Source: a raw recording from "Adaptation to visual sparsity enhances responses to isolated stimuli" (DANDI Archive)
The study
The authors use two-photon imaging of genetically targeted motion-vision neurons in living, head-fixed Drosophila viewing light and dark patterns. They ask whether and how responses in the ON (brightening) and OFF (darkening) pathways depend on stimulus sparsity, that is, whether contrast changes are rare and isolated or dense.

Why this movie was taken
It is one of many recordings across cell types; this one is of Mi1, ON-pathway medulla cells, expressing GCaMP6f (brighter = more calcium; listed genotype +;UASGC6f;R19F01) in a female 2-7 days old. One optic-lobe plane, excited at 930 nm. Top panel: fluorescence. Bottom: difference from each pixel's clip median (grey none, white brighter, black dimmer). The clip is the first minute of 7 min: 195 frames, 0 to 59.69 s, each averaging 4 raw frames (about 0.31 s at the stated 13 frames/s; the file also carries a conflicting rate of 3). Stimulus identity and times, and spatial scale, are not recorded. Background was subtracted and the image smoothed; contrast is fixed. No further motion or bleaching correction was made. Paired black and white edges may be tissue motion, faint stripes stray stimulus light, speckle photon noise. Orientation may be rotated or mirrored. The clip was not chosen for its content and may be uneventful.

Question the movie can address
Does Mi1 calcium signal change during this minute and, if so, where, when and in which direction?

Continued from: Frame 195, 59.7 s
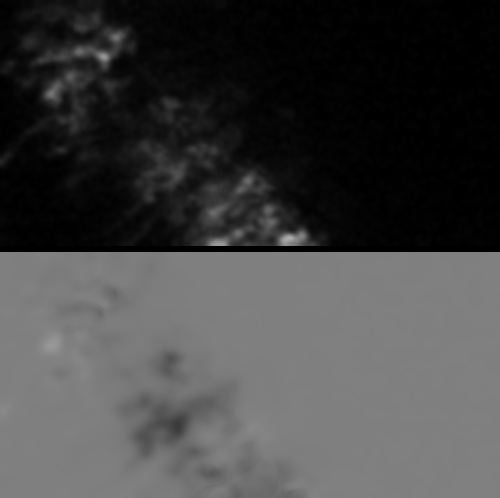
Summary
Mi1 neurons form a repeated array across the medulla. From other work, brightening relieves glutamatergic and GABAergic inhibition of Mi1 [PMC6845231], calcium enters, and Mi1 excites T4. Here calcium repeatedly rises and clears in neighbouring arbors, probably driven by changing light at different retinal points.

Signal falls across the strip from 0.3 to 1.2 s, recovers by 4.0 s and peaks at 4.3 s. From about 7 s, brief surges recur roughly every 6.1 s: near 7.4, 13.2, 19.7, 25.5, 31.7, 37.5, 44.3, 50.2 and 56.0 s, those at 19.7 and 44.3 s being weak or partial. The order alternates: the end opposite the brightest one leads at 7.1, 31.7 and 56.0 s, and the brightest end or the middle leads at 12.9, 25.5, 37.5 and 49.8 s, by one averaged frame. Between surges, activity becomes local. One patch beside the brightest end stays high from about 9.5 to 25.5 s, with a raised middle beside it; the brightest end is active around 37 s and from 41 to 44 s. By 45.2 s most columns are low, and the middle core then stays mostly depressed. The strip's average falls by about half over the minute, but the opposite end's far arbors still surge as brightly at 56 s as at the start, so general bleaching is not the main cause.

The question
The movie answers the question partly. Mi1 signal clearly changes, upward and downward, across the strip and within local bouton groups. The opposite end rises at 7.1 s, the brightest end follows at 7.4 s, and the reverse happens at 37.5 and 37.8 s; signal is low almost everywhere except the brightest end at 45.2 s, and the middle core is still about half below its median at 59.7 s. Rapid, nearly all-positive gains, with neighbouring columns out of step and bouton patterns unchanged, support real calcium changes. The tissue shifts slightly in several surges, so fine edges are unreliable, and focus drift may add to the long deficits. Without stimulus times, neither ON selectivity nor dependence on sparsity can be judged.

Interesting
1. The surges recur about every 6.1 s and reverse order from one to the next, so the full cycle is near 12.2 s. A bright feature crossing the retinal map back and forth could explain this; I am confident of the rhythm, moderately of the alternation, and less of the cause. Aligning all seven minutes to stimulus logs would test it. The conflicting frame rate makes the absolute period less certain than the regularity.

2. The patch's 16-second plateau does not repeat with the surge cycle. Mi1 holds a plateau during steady light in other work [PMC6845231], so a separate local stimulus is possible, as are history-dependent gain, behavioural state or focus drift; confidence is low. Repeating identical stimuli with a calcium-insensitive red marker and walking measurements would separate these.

3. The middle core stays low after 45 s yet nearly doubles from that level at 56 s, keeps its bouton pattern, and is no dimmer than in the troughs near 2 and 5 s. This favours low calcium over lost focus, but darkness and active inhibition cannot be separated here. Receptive-field mapping, centre-versus-surround stimuli and volumetric imaging could separate them, followed by silencing candidate inhibitory inputs such as C2, which restrains Mi1 [PMC13211874].

